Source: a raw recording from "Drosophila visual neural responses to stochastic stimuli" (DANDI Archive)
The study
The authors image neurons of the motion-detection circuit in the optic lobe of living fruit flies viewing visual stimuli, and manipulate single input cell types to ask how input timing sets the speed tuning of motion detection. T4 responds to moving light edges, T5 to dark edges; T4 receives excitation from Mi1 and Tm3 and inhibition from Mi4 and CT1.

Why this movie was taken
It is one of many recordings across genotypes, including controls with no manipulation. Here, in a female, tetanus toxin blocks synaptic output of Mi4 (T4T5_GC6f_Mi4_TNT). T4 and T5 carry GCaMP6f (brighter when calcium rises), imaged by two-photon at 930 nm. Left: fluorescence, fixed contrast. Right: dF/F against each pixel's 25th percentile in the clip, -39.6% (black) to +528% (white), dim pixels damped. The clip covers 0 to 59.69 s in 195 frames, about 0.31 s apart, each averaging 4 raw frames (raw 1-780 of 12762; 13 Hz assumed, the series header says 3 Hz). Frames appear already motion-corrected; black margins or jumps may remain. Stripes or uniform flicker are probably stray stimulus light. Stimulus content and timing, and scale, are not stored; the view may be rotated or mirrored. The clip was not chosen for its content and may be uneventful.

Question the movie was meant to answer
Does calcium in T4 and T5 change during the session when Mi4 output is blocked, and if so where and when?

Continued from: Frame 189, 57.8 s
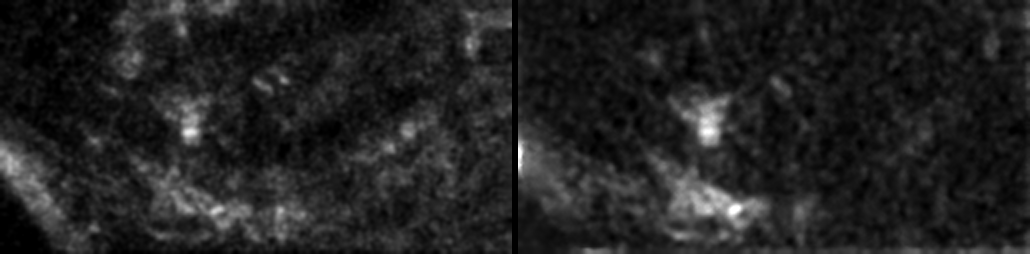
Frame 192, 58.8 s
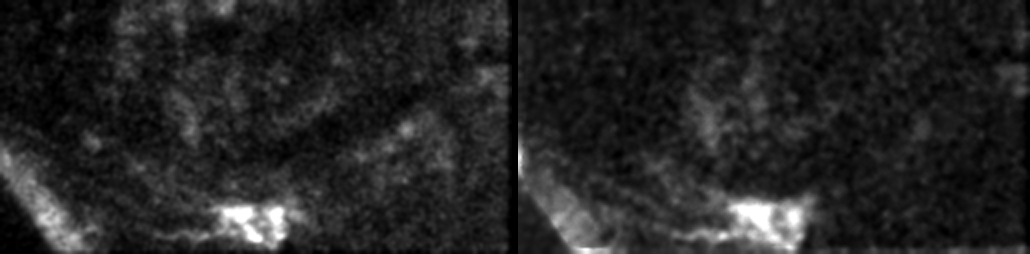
T4/T5 calcium now moves along the lowest neuropil, away from the tissue edge, and ends in one strongly active arbor cluster. The original hazy patch fades from 58.2 s as the varicosity's surroundings brighten and a second patch farther along strengthens; by 58.8 s these two sites nearly join and are far brighter. This corrects my 57.8 s note: because the first patch does switch off, an edge recruiting neighbouring columns is again plausible. The V-shaped arbor between the bands fades to a diffuse trace by 58.5 s, so its drive has probably ended.

The order repeats the first wave: V-shaped arbor, then near patch, then a shift outward along the lowest neuropil, as from 7.7 to 9.8 s. The wave near 34 s ran the other way in the upper neuropil, so the stimulus may alternate in direction. Such a repeat is hard to explain by spontaneous activity.

A thin process reaching back toward the tissue edge was already visible at 57.8 s and now appears continuous with the cluster, perhaps as a feeding neurite. The cluster lies at the field margin, so movement may exaggerate the final jump, but the build-up from 58.2 s favours calcium. With Mi4 blocked, strong activity remains local.

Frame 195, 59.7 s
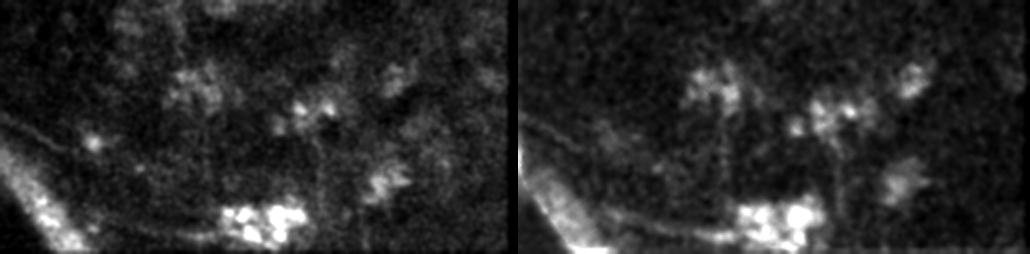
T4/T5 calcium spreads from one cluster to several separate arbors and the neurites that probably feed them. The lowest cluster stays bright throughout, resolving into distinct terminal-like beads, so movement explains its brightening less well than I allowed at 58.8 s. Its thin process can now be followed back almost to the tissue edge, supporting a feeding neurite. A spot with a short process between the bands peaks at 59.1 s and is almost gone by 59.7 s.

Three upper arbors and a far lower-band patch emerge by 59.4 s and strengthen together. Stalks from two upper arbors become visible at 59.7 s, much as at 11.4 s, supporting calcium entry into whole neurites, although the near-edge fibre also sharpens, so focus may contribute. The lower cluster followed by stalked upper arbors repeats the sequence of 10.2 to 11.4 s, and the background light is rising again, so a recurring bright edge that reaches the bands at different lags fits best.

Across this minute, Mi4-blocked T4/T5 cells show local transients that return with each change in the background light. An unblocked fly is broadly active after the first two brightenings too, so timed visual responses survive the block; whether their tuning has changed cannot be determined here.

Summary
T4 and T5 compute the direction of moving edges from neighbouring points in space. Their arbors follow a retinotopic map, so a moving edge should recruit neighbouring columns in turn. Mi4 normally supplies T4 with inhibition; here tetanus toxin blocks its output.

GCaMP6f reports local calcium transients that come in waves. After a brief burst at 0.3 to 0.9 s and several quiet seconds, activity passes between arbors away from the tissue edge (8 to 13.5 s) and fades by about 15 s. Isolated arbors follow, then activity shifts outward again from 23 s to a far neurite that peaks at 27 s. A wave at 33 to 36 s lights upper arbors in the opposite order, toward the edge. The field is nearly silent at 40.0 s and quiet near 46.8 s. Activity runs toward the edge at 47 to 48.6 s, fills far arbors until 54 s and falls by 55 s. From 56.6 s the first wave's sequence returns in the same places about 49 s after it began.

The dim background, probably stray stimulus light, rises near 10, 35 and 59 s and falls near 22.5 and 48 s. The largest waves accompany the rises. Bright edges driving T4 and dark edges driving T5 are the likeliest causes.

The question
Yes for whether, where and when; no for what Mi4 block changed. Calcium in T4/T5 changes repeatedly and locally. The broadest waves, in the lower band, lowest neuropil and upper arbors, come at 8 to 14, 33 to 36 and 57 to 59.7 s; smaller ones, including the far arbors, come at 23 to 28 and 47 to 54 s. The tissue-edge strip roughly doubles in all three brightenings and in neither dimming, so it probably holds neurites excited by brightening. Near-silence at 40.0 s shows that the block does not leave this field continuously active.

A Mi4-driver fly without toxin shows similarly timed waves, and its strongly active area after the first halves about as fast (1.3 s, against 1.5 s here). Imaging planes differ and each is one fly, so tuning cannot be compared. Stimulus timing is inferred, and T4 and T5 are not directly separated. Thin near-edge fibres may partly reflect focus. This is only the first minute of the recording.

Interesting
1. The waves at 8 to 11 s and 57 to 59.7 s recruit the same arbors in the same order, while upper arbors reverse their order near 35 s. Bright edges may alternate in direction, with overlapping T4 subtypes answering each. Moderately sure of the repeat, less of the subtypes. The stimulus log and layer registration would test this; incomplete direction selectivity is the alternative.

2. The tissue-edge strip brightens with light increases only, here and in a second Mi4-blocked fly. It may be the medulla layer that holds T4 dendrites. Low to moderate confidence. A T4-specific driver, or an anatomical stack, would show which neuropil it is.

3. Thin stalks appear with active arbors at 11.4 and again at 59.7 s, in matching places. Calcium may enter whole neurites, linking dendritic and axonal signals. Moderately sure, because focus also shifts. Sparse labelling with fast volumetric imaging could compare calcium timing along single cells.

